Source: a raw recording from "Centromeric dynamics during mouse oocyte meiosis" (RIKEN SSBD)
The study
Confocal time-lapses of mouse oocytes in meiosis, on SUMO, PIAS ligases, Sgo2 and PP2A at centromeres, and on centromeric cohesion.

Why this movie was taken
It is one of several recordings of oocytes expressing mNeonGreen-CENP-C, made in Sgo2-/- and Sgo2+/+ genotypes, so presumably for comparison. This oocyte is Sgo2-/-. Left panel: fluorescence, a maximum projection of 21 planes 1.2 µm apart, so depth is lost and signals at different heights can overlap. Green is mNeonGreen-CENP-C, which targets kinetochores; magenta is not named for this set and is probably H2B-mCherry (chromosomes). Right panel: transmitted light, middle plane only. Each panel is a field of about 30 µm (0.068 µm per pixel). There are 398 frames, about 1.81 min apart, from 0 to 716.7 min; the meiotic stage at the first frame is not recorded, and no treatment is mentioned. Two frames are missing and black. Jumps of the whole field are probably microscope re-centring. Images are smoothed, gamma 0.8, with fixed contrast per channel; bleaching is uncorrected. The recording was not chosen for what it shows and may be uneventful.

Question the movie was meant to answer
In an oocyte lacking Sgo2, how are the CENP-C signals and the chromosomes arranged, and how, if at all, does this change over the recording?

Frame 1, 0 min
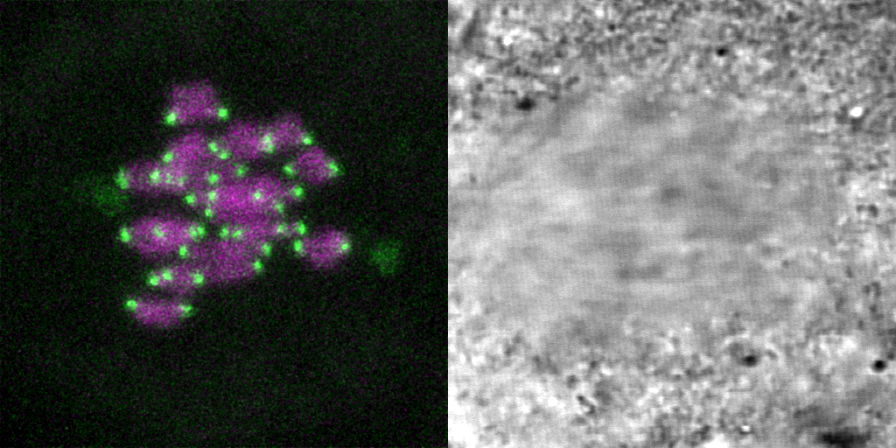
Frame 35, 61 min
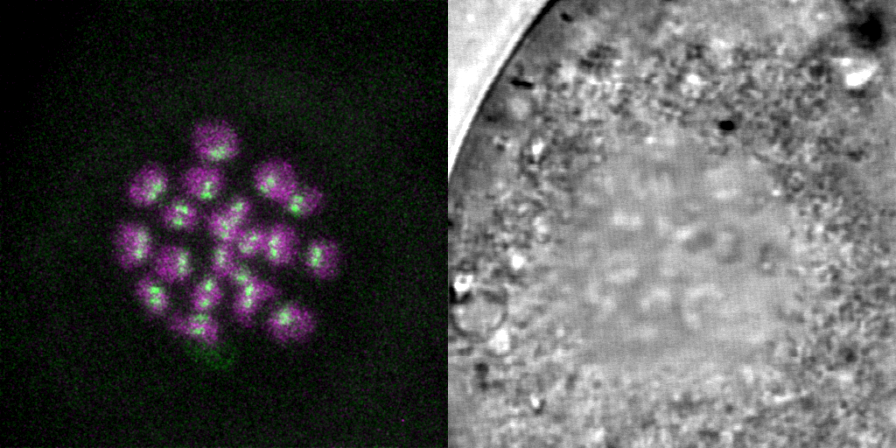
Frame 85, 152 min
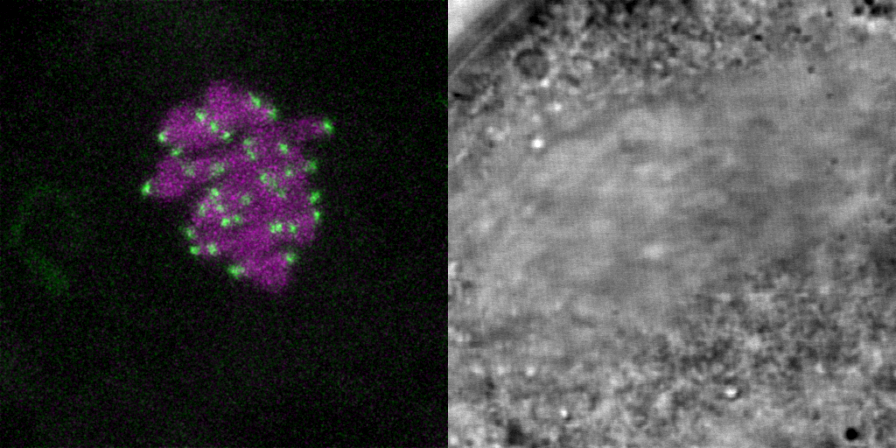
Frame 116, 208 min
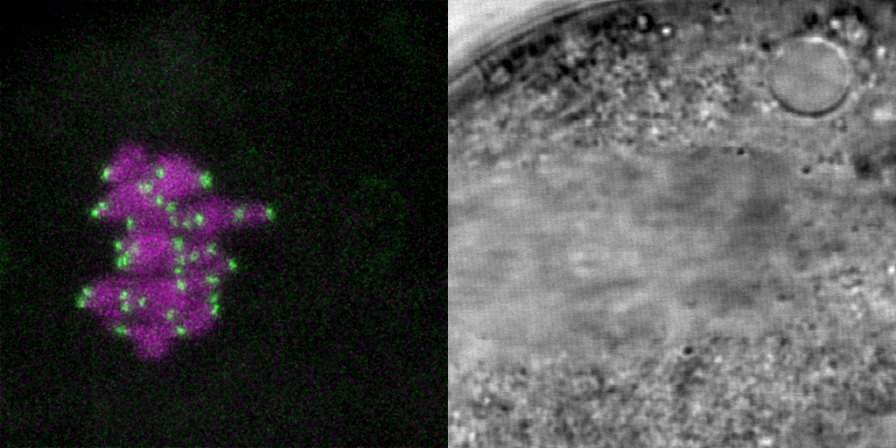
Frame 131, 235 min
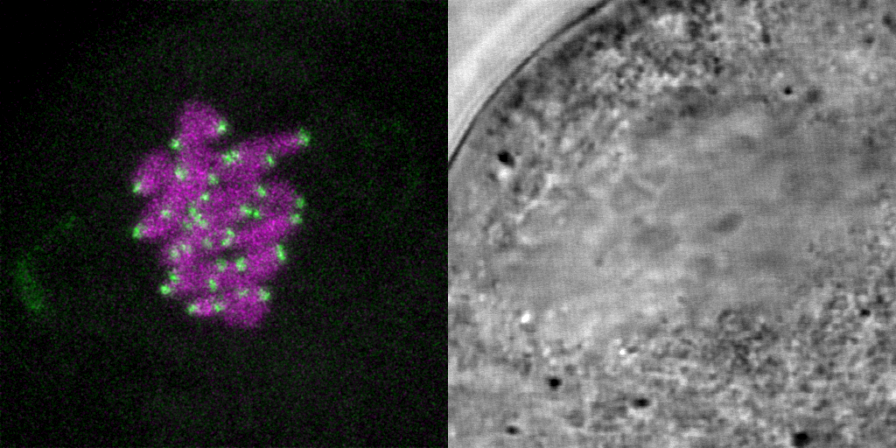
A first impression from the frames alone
The probable spindle pole broadens from a compact patch to a wide ring or arc, then to two separated patches. At 0-40 min each patch is compact, roughly 2 µm across. By 123-152 min the patch is a loop, at 347 min a nearly closed ring about 8 µm wide, at 430-552 min a broad arc, and at 585-717 min two patches about 8-11 µm apart. The notes treat the arc as a ring-like pole seen obliquely but do not consider net widening. Acentriolar poles in mouse oocytes are known to be broad. Progressive widening or opening during long metaphase would be a change in pole organisation, perhaps loss of focusing or dispersal of pole material. Changing tilt can alter apparent shape, but tilt should not change the true width of a ring across the spindle axis. Similar patches exist in Sgo2+/+ oocytes, so this is not claimed as an Sgo2 effect.

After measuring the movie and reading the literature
A faint ring at the spindle pole widens
In one mouse egg cell that stayed undivided for 12 hours, a faint ring, probably at one end of the chromosome-separating spindle, came to look wider (about 8 to 13 micrometres across) and patchier; smaller widening was seen in two of five other egg cells and not in three.

The tests that would settle this, a pole marker, the z-stacks and oocytes without the reporter, cannot be run on these projections. The claim below is therefore about projected width.

Mouse oocytes build spindle poles without centrioles, from many organising centres that fragment and merge (PMC4501430); finished poles are described as rings at the ends of a barrel (PMC3777981). In this Sgo2-/- oocyte, faint green arcs and nearly closed loops sit beyond both ends of the chromosome array and move with it. They are probably those rings (inference).

One pole could be followed to the end. Its outer span was 7.7-8.0 µm at 119 min, 9.1-9.3 at 318, about 11 at 513 and 12.8-13.0 at 715 min, at three thresholds. One-, three- and seven-frame averages agree in most well-segmented frames, so averaging did not create the trend, although three of thirteen frames were unstable and empty boxes can return large spans from specks. Brightening does not explain it.

Projection is the main doubt. A complete tilted ring keeps its diameter, but this ring is patchy, and roll is invisible. Plate aspect ratio changed from 0.74 to 0.62 by about 580 min. From the 530-580 to the 680-717 min window it was constant while the span rose from 11.0 to 12.6 µm. That smaller gain is the firmest part.

Two points of the first reading do not hold as stated. At the start a second, dimmer focus lies 6.5-8.6 µm from the bright one, and the spindle turns nearly end-on at about 61 min, so compact-to-loop mixes foci, rotation and merging. At the end, the two patches are arms of one arch whose crown is dim but above the interior.

Across oocytes, increasing span was seen in 3 of 6: this one, one other Sgo2-/- and one Sgo2+/+ . It was not consistent in 3 of 6: Sgo2-/- L4 stayed near 6 µm, Sgo2-/- L8 kept compact foci at one pole, and Sgo2+/+ L1 was faint and did not grow. The three-foci pole of the Sgo2+/+ oocyte appeared to narrow. This fits neither a Sgo2 effect nor a universal programme.

Best account: known ring-shaped pole, probably enlarging in an oocyte that never enters anaphase (65%). The cause is untested; cortical flattening, accumulation and weaker focusing remain open, and dispersal is not shown. Widened poles in arrested mutants are in print (PMC8586017). What may be new is only hours-long growth of one ring in one live oocyte, within a limited open-access search.

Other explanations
(a) Changing view or roll of an incomplete ring of fixed size (30%). For: plate aspect ratio changes until about 580 min; crown dim late; ellipse fits unstable. Against: loops at 119-144 min look nearly closed; +1.6 µm after 530 min at constant aspect ratio. (b) Threshold, noise, bleaching or averaging (5%). For: empty boxes yield large spans from specks, some frames unstable. Against: contours lie on the arc, and threshold and averaging tests agree in most late frames. (c) Flattening against the cortex, as a cause of true enlargement (30%, not exclusive, untested): the followed pole faces the cortex as it widens. (d) Non-pole structure such as membrane or vesicle (10-15%): unlikely because signals lie at both ends and move with the array. (e) Sgo2-specific defect (5%): one of two Sgo2+/+ oocytes reaches 8-9 µm; two of four Sgo2-/- do not widen.

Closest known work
Nearest: PMC3777981 (passages opened): gamma-tubulin and mDia2 rings at the ends of barrel-shaped mouse oocyte spindles. Same: ring-shaped wide pole. Differs: no ring size followed over hours in the passages read. PMC5797964 (passages opened): pole width in 3D in live controls and HSET oocytes at NEBD+1h30 and about +7h; same quantity, control trend not extracted, no 12 h series seen. PMC4501430 (passages opened): live Cep192, MTOCs fragment, stretch to ribbons, merge at poles; late widening not seen in passages. PMC8586017 (passages opened): Cenp-V-/- oocytes arrest in metaphase I with diffusely widened poles; other mutant, tubulin-based. PMC7253481 (passages opened): mouse oocyte MTOCs and a CENP-C reporter; no pole ring in passages. Left as possibly new: only the hours-long growth of one ring in one live oocyte.

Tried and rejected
Fixed k=4 segmentation broke arcs. Automatic tracking produced speck and edge outliers. Ellipse fits clipped late arms, not used as diameters. First montage failed on a black frame, rerun. My earlier statement that the view is stable after about 430 min was wrong: a check shows plate aspect ratio changing until about 580 min, and the claim is narrowed to after 530 min. L4 and Sgo2+/+ L1, previously unmeasured, were measured and do not show broadening. Not possible here: 3D ring fit, pole marker, reporter-free control, roll measurement.

